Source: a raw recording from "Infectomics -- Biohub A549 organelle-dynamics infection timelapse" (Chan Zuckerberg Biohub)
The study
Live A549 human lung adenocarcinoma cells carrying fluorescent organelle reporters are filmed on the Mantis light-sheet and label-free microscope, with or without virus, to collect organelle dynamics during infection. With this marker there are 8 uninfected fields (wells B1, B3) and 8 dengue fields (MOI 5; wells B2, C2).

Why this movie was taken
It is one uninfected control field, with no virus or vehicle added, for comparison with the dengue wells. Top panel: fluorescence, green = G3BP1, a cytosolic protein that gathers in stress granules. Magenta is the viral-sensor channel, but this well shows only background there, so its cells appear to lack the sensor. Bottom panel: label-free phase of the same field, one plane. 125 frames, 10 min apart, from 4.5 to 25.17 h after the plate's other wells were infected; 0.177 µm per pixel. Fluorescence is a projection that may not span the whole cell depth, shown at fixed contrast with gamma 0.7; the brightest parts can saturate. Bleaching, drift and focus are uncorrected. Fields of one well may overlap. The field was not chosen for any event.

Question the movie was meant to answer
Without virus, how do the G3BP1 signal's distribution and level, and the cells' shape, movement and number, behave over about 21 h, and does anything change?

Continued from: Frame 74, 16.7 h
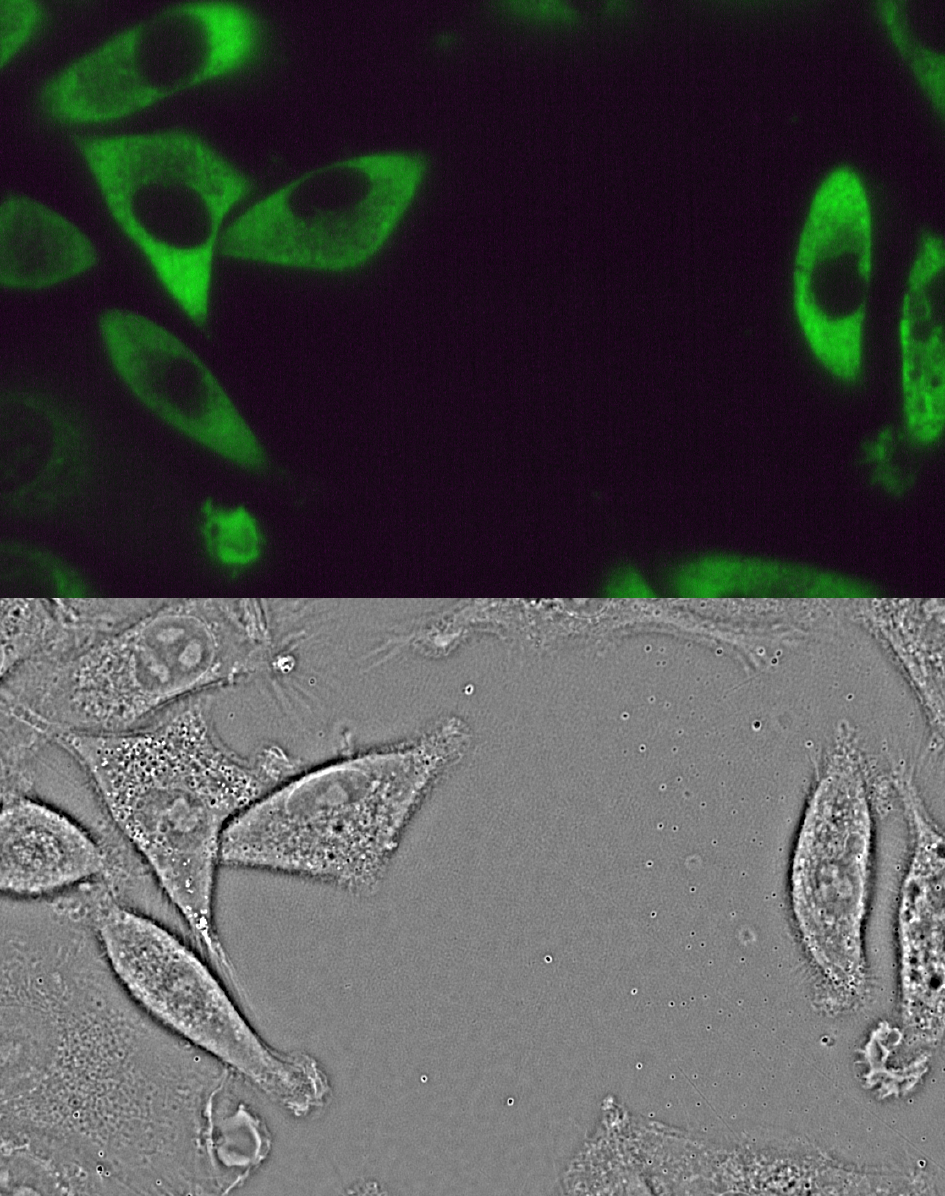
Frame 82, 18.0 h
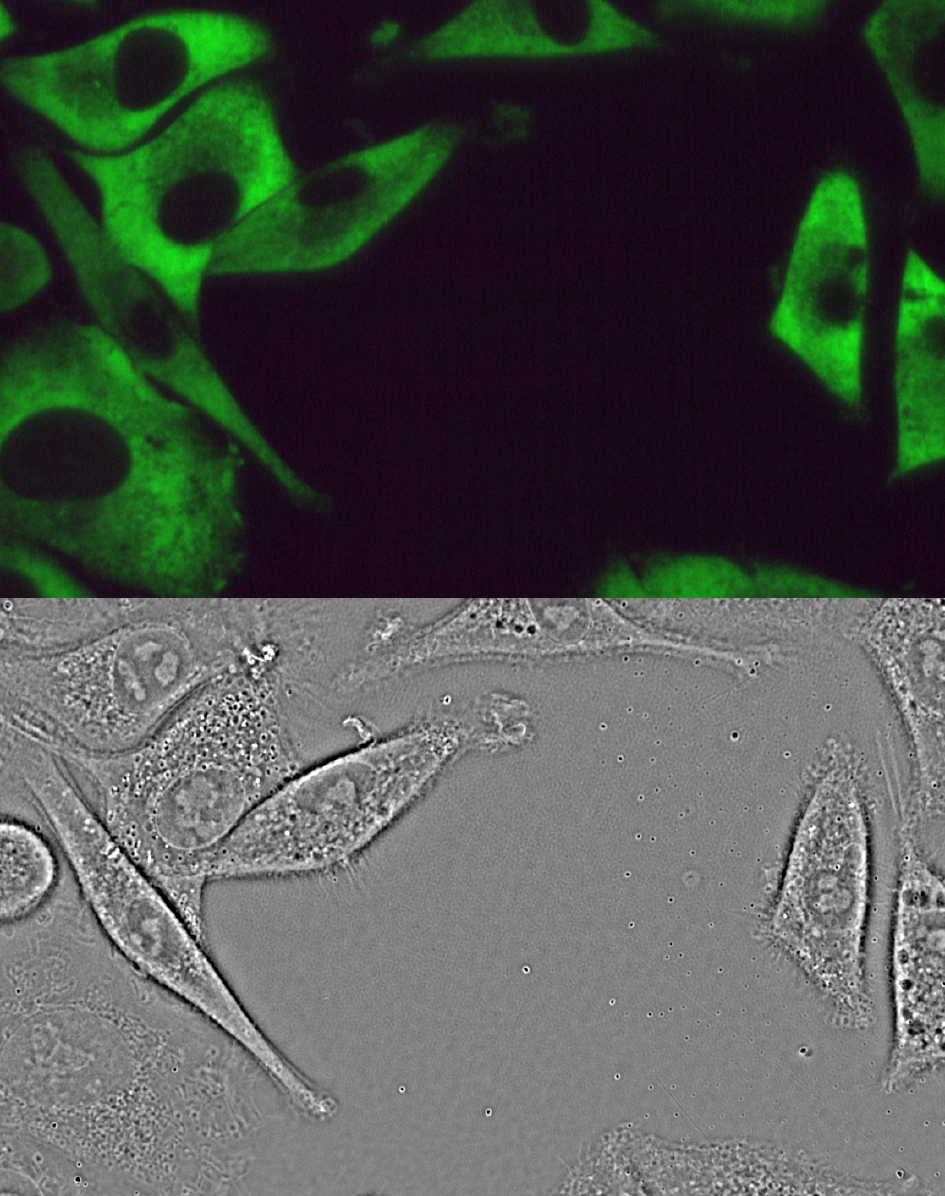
The lower daughter from the 13.5 h division stretches into a long spindle, rebuilding the upper process it had withdrawn by 16.5 h. It extends that process steadily from 16.8 h, slipping between its vesicle-filled neighbour and the flat cell, while its lower end stays extended. Its G3BP1 dims again as it lengthens, as expected if the cytoplasm thins. Its sister loses its point by 16.8 h and is a smooth dome by 18.0 h, so its respreading failed a second time; weak adhesion is likely, and it is not visibly blebbing.

The spindle-shaped cell narrows behind a ruffle pushed into open substrate by 17.8 h. The right-hand oval cell moves its ruffling from tip to flank and draws out a flank corner by 18.0 h, probably at a new adhesion.

The folded body vanished within one interval, which fits a collapsing ruffle or a drifting fragment. The flat cell's G3BP1 all but disappears at 16.8 h, flickers, then brightens sharply by 18.0 h as thin cytoplasm elsewhere appears too, indicating focus shifts. Apparent reporter level in so thin a cell therefore depends strongly on imaging depth. G3BP1 stays dispersed.

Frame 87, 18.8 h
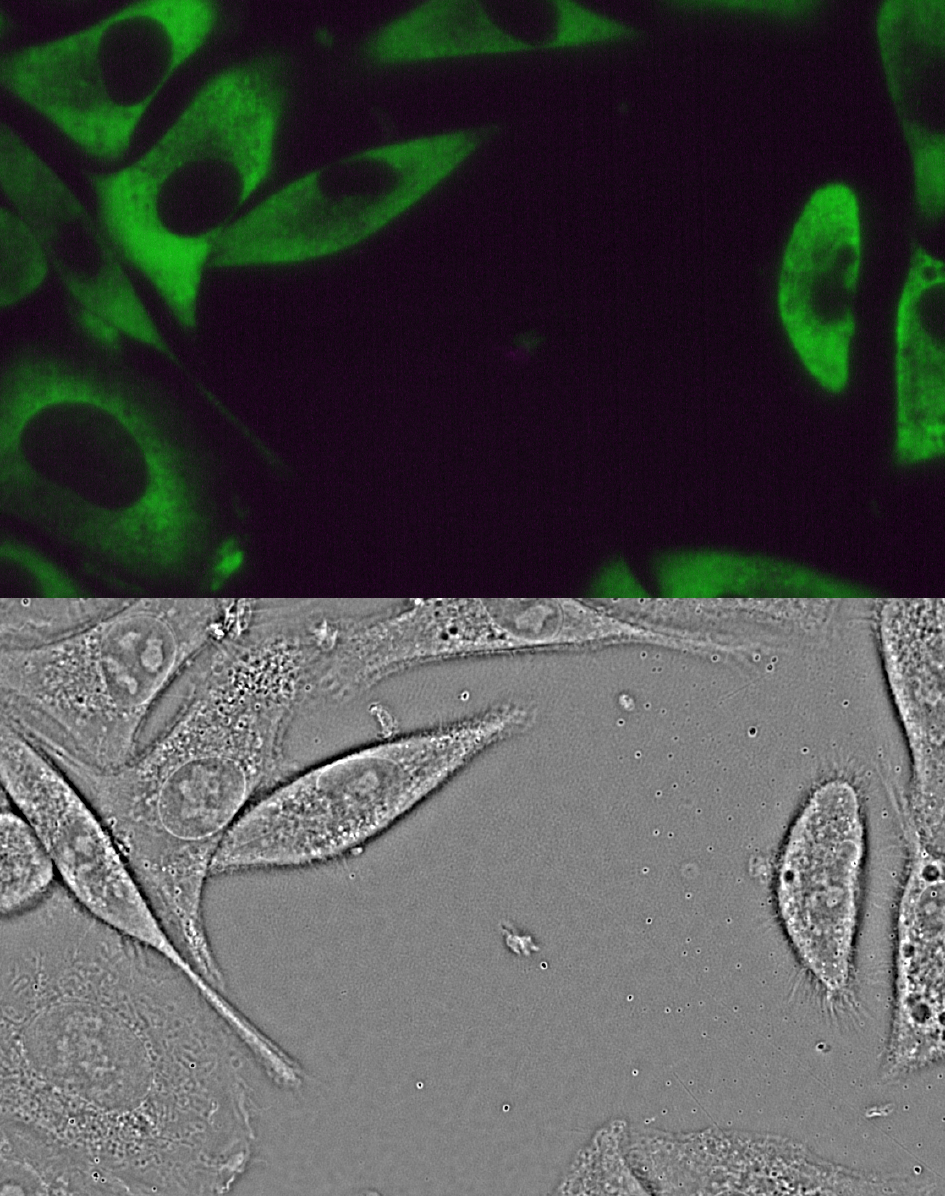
The lower daughter from the 13.5 h division is now migrating along its upper process, with its lower end as the rear. Its nucleus and cell body advance steadily between the vesicle-filled neighbour and its sister, while the lower process thins into a long tail whose tip hardly moves. Rear adhesions probably still hold, so the cell stretches before it can release. The sister loses its smooth dome shape and looks lower and more textured by 18.8 h, perhaps a third attempt at spreading.

The right-hand oval cell raises a flank ruffle at 18.2 h, loses its corner by 18.3 h and contracts into a crescent fringed with retraction fibres. That corner adhesion did not last; the persisting nuclear void argues against mitosis. The spindle-shaped cell also loses its tip ruffle by 18.3 h.

G3BP1-bright folds at the flat cell's margin match a curled edge in phase at 18.8 h, which favours the ruffle reading of the 16.7 h body. Elsewhere G3BP1 stays dispersed.

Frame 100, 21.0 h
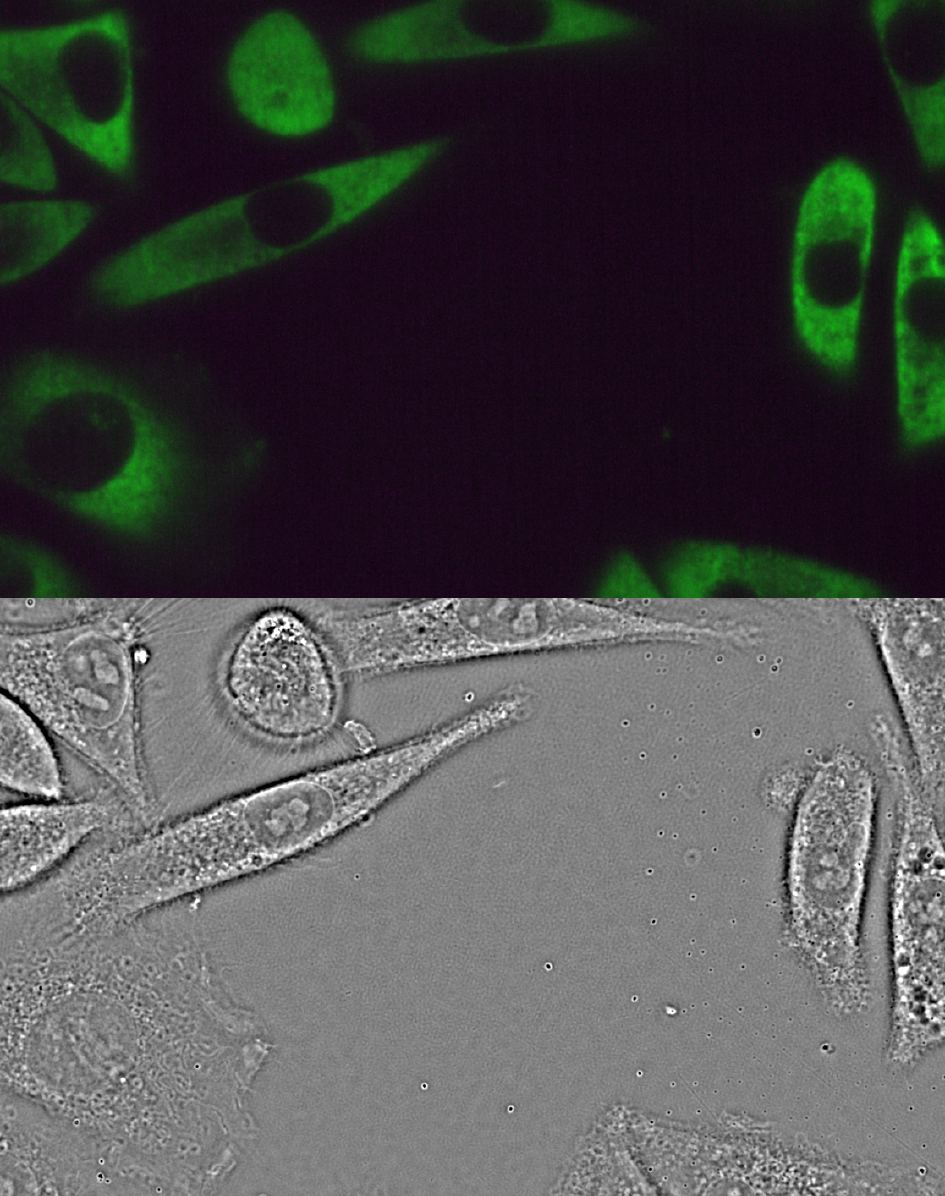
The vesicle-filled cell has very probably entered mitosis. It draws in its lower tip from about 19.8 h and is a broad-based triangle by 20.3 h, with its nucleus still excluding G3BP1 at 20.8 h. By 21.0 h it has rounded on radiating retraction fibres and G3BP1 fills it without a nuclear void, so final rounding and probable envelope breakdown took about 10 min or less. No blebbing or fragmentation suggests death.

The lower daughter from the 13.5 h division completes the rear release anticipated at 18.8 h: its tail thins to a thread, frays by 20.7 h and is gone by 21.0 h, leaving a compact body. Its sister now extends a tapered end, so its respreading may finally be holding.

The spindle-shaped cell lengthens into the space its rounding neighbour vacates, and its nucleus follows, suggesting reversed polarity. The right-hand cell re-elongates and ruffles at its ends and flank. Folds at the flat cell's margin come and go, as ruffles would. G3BP1 stays dispersed, without granules in the rounded cell.

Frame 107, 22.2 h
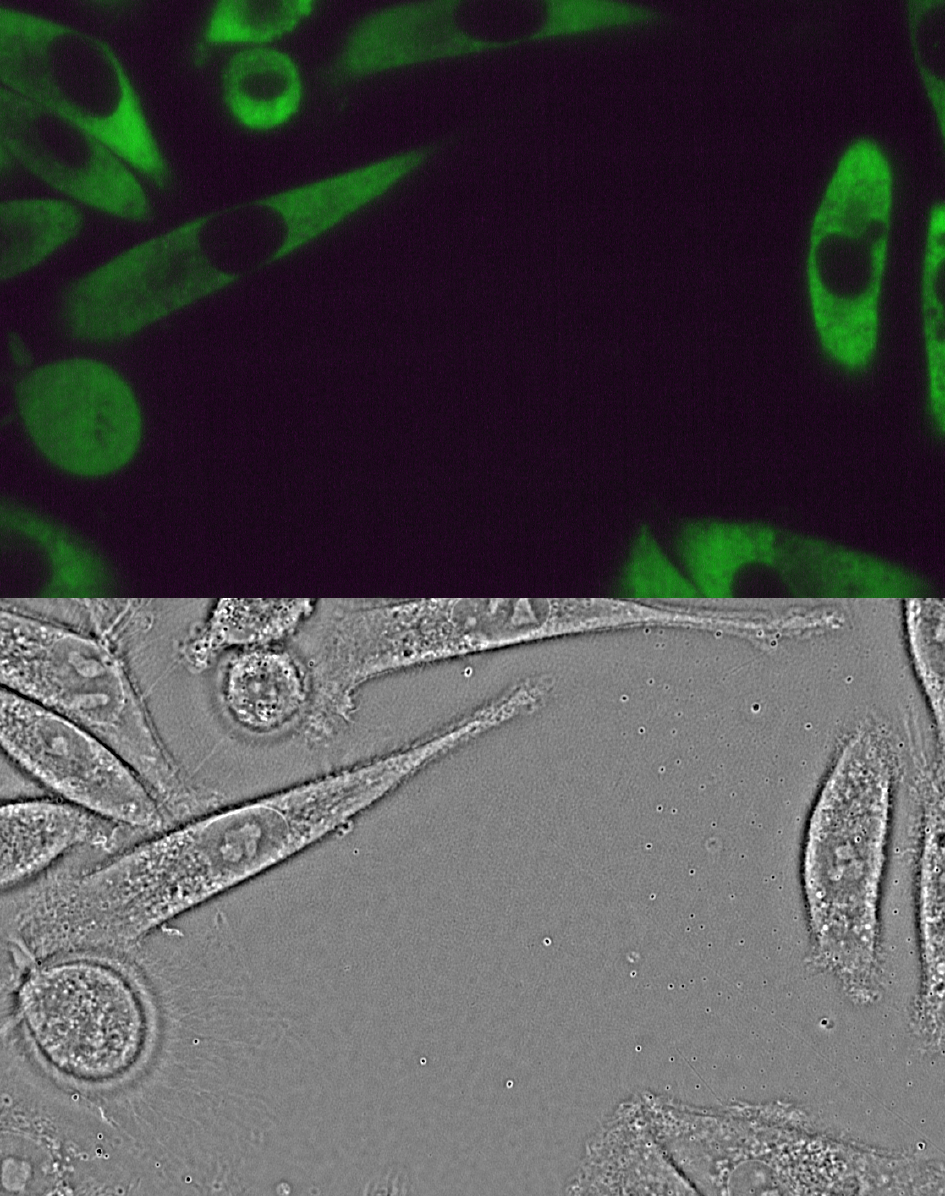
The flat cell enters mitosis as the vesicle-filled cell finishes it. The flat cell is still widely spread with a dark nuclear void at 21.7 h. By 21.8 h it has collapsed onto radiating retraction fibres and its nuclear area is only slightly paler than the cytoplasm, so G3BP1 is probably entering through a failing envelope. By 22.2 h it is round, with faint central patches that are probably chromosomes. Its thin margins become uniformly bright as they draw in, supporting cytoplasmic thickness as a strong influence on signal.

The vesicle-filled cell, round until 21.3 h, deforms at 21.5 h and is two bodies by 21.7 h, confirming the mitosis inferred at 21.0 h. Its lower daughter stays round but regains a clear G3BP1-free void by 21.8 h, probably a re-forming nucleus; the irregular sister lies partly out of view. The daughters of the 13.5 h division, farther left, are both tapered interphase cells.

The spindle-shaped cell's lower end and nucleus keep advancing, supporting reversed polarity. G3BP1 stays dispersed, without stress-granule-like clusters, in both dividing and interphase cells.

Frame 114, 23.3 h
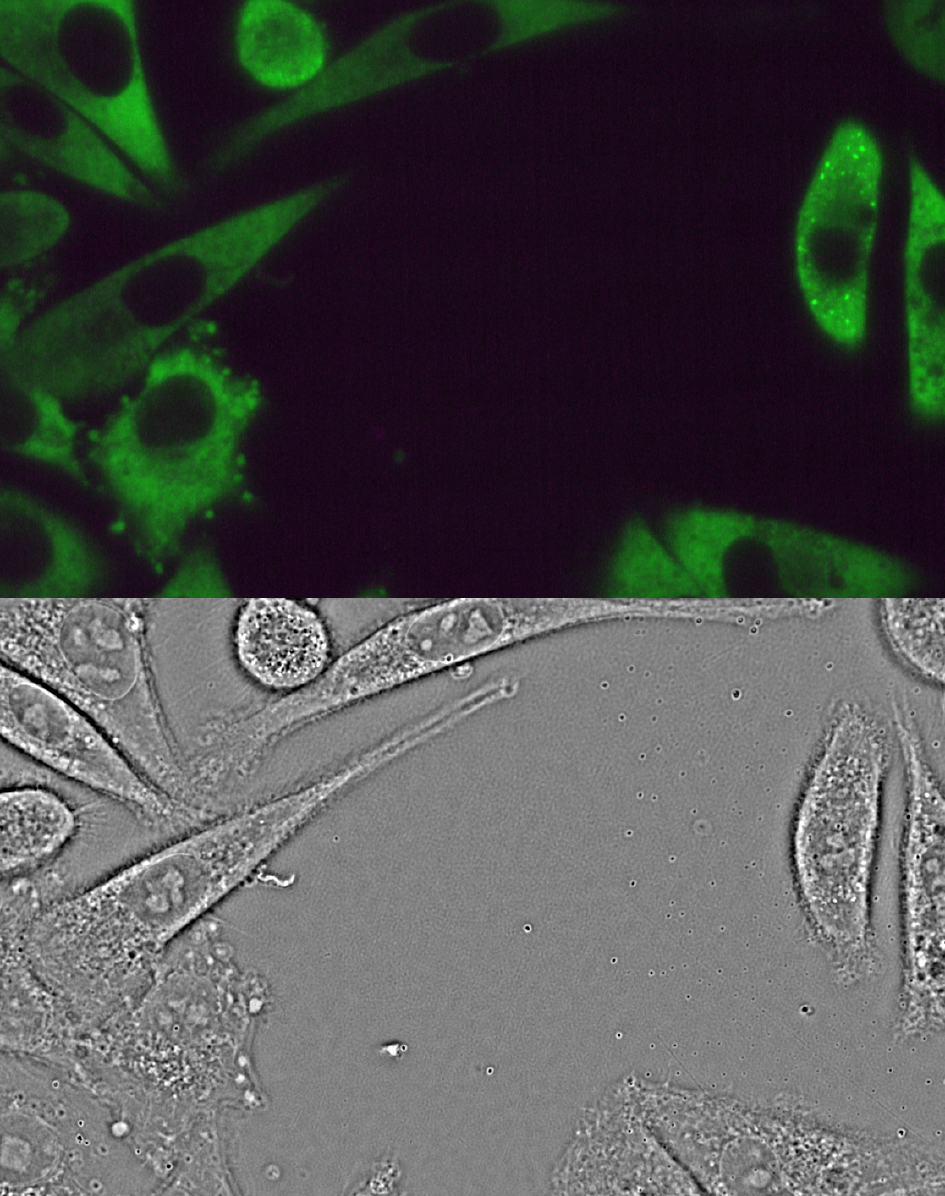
The right-hand oval cell now departs from the dispersed G3BP1 state. Sparse spots emerge around 23.2 h, and by 23.3 h about 15–20 bright puncta are scattered through its cytoplasm, against a handful before; they are probably early stress granules, formed when mRNA leaves stalled polysomes. It stays spread with its nucleus still excluding G3BP1, and its immediate neighbour shows no such change, so a cell-specific stress is likelier than a field-wide one. The cause is unknown, but virus was not added.

The formerly flat cell completes its division. It is round until 22.5 h, blebs violently from 22.7 h and by 23.0 h has given two bodies with G3BP1-free nuclei, the one in full view respreading quickly. Its G3BP1-filled blebs shrink to small beads at the margin, so these are membrane protrusions rather than granules.

A cell at the upper right edge enters mitosis. Its nucleus is still dark at 22.8 h; by 23.0 h it has rounded and G3BP1 fills it, and at 23.2–23.3 h a dark streak, probably chromosomes, crosses its centre.

The vesicle-filled cell's round lower daughter loses its visible nuclear void by 22.8 h and stays spherical. It divided only about an hour earlier, so thickness or focus probably hides the nucleus.

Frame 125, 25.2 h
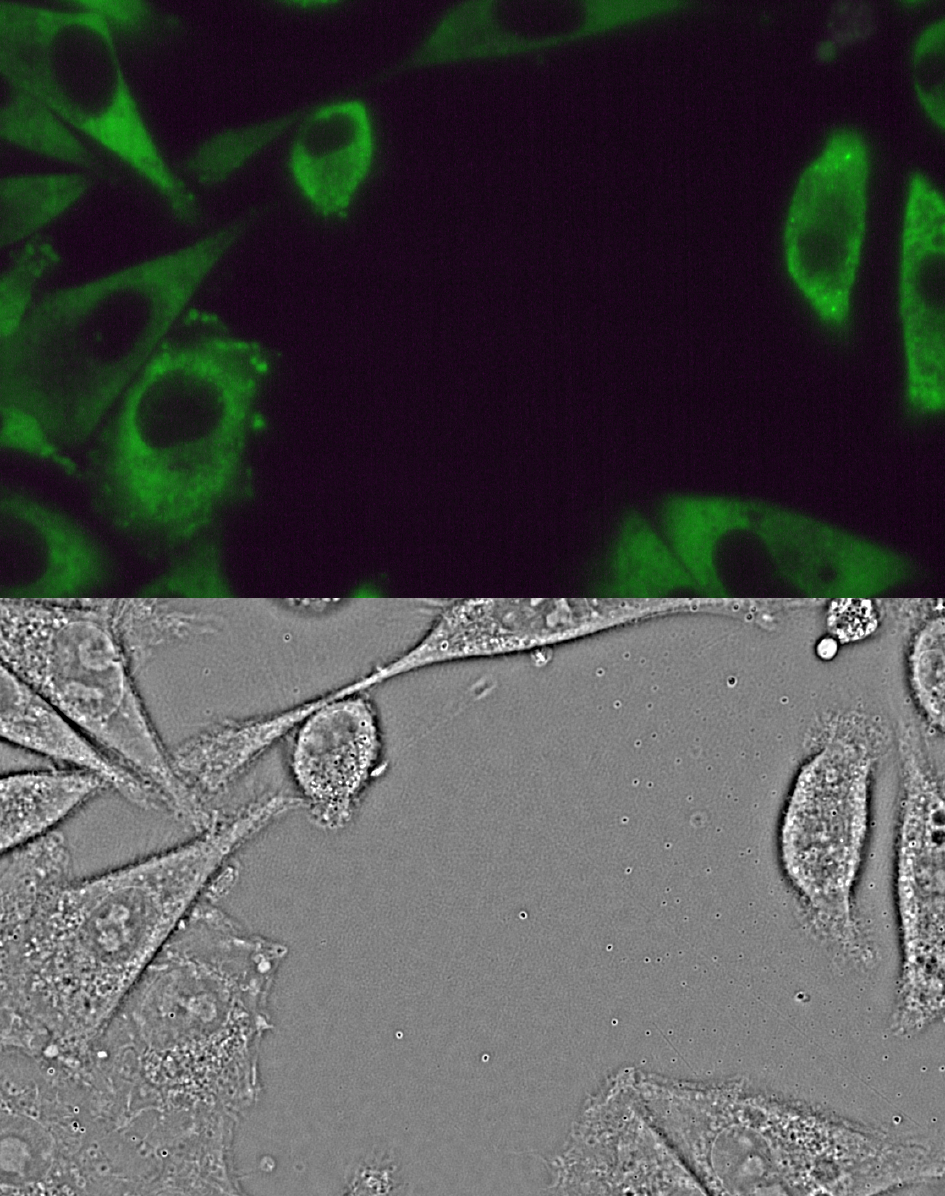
The right-hand cell's G3BP1 puncta are strongest at about 23.8–24.0 h, then fade: roughly half as many strong ones remain by 24.7 h, and about ten softer spots persist at 25.2 h. If these are stress granules, translation may be recovering and freeing their mRNA. Its nuclear void also blurs while its neighbour's stays equally dark, so a field-wide focus shift is unlikely, but a change in this cell's own height could hide puncta. No other cell develops a similar field of puncta.

The upper right cell divides at the field edge: an indentation forms by 23.5 h, and by 23.7 h there are two bodies, the lower with a G3BP1-free void.

The vesicle-filled cell's round lower daughter proves to be in interphase and begins to spread late, more than two hours after separating. It pushes a ruffle downward by 24.0 h, regains a clear G3BP1-free nucleus at its rear by 24.3 h, and crosses the upper-edge elongated cell, whose trailing process thins to a thread. The spindle below retracts its long tip as its nucleus advances the other way, leaving a fibre behind. The newly divided flat cell stays spread with beaded margins.

A granular body drifting past from 24.3 h, faint in both channels, is probably dead-cell debris, but no resident cell visibly dies. Without virus, G3BP1 thus stayed mostly dispersed through crawling and repeated divisions.

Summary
These uninfected A549 cells kept G3BP1 mostly dispersed in the cytoplasm while they crawled and divided. The nuclear envelope keeps G3BP1 out of interphase nuclei, and G3BP1 fills that space in mitosis. In other work, G3BP1 condenses with mRNA released from stalled polysomes to form stress granules (PMC10824102). Four cells divided largely in view: the uppermost cell (7.3–8.5 h), the dimmer lower-left cell (13.0–13.7 h), the vesicle-filled cell (20.8–21.7 h) and the flat cell (21.8–23.0 h). A fifth divided at the upper right edge (23.0–23.7 h), and the upper-edge cell probably divided too (4.8–6.0 h), with one product hidden. Most rounded cells visibly stayed on retraction fibres, and no new stress-granule-like clusters appeared during division. Between divisions, competing ruffled fronts, transient adhesions and rear release drove migration; the lower 13.5 h daughter released its tail by 21.0 h. The clear exception to dispersal was the right-hand cell, where scattered puncta appeared around 23.2 h, peaked at about 23.8–24.0 h and partly faded by 25.2 h. No resident cell visibly died.

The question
The movie answers this partly. Distribution is clearest: G3BP1 is diffuse and nucleus-excluded at 4.5, 10.0, 14.5 and 18.0 h, and in most cells at 25.2 h, so division and crawling need not trigger granules. The right-hand cell shows that puncta can arise without virus; for Zika work, under 10% of untreated mock-infected cells were reported to hold granules (PMC6613768). Level falls: the brighter cell areas drop to about 46% of their starting signal. Four other fields, from this well, another uninfected well and a dengue well, drop to 43–57%, so bleaching or another shared imaging change is likelier than a biological loss, though falling expression is not excluded. Shape and movement changed throughout without visible decline. Divisions added cells, yet exits and entries prevent a true count, and the open centre stayed empty. One unselected field cannot give control-well rates or a dengue comparison.

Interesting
1. The right-hand cell's puncta could be reversible stress granules, perhaps from local metabolic stress or illumination. I am moderately confident that they are real condensates, less so that they dissolved, because some remained and the cell's own nucleus also blurred, although its neighbour's did not. Imaging full depth with TIA1 or poly(A) RNA markers, adding cycloheximide, and varying light dose would test this.

2. Daughters respread at very different rates. The uppermost cell's pair flattened within about 30 min. Of the 13.5 h sisters, one migrated while the other repeatedly failed to spread through 18.0 h and held a taper only by 21.0 h. A daughter of the vesicle-filled cell stayed round for over two hours. They may have inherited unequal adhesions or met different crowding. The difference is clear, its cause is not. Labelled paxillin and tracking of many sister pairs on micropatterns would separate these explanations.

3. The uppermost cell's perinuclear G3BP1 bar persisted from 4.5 to 7.3 h, broke into spots as the envelope failed at 7.5 h, left one spot at 7.7 h and was gone from view by 7.8 h. Mitosis may dissolve a stable condensate, although an aggregate could simply have left focus. A similar spot beside the right-hand cell's nucleus recurred for hours without division. My confidence is low. Photobleaching recovery, envelope labelling and full-depth imaging through mitosis would distinguish these.

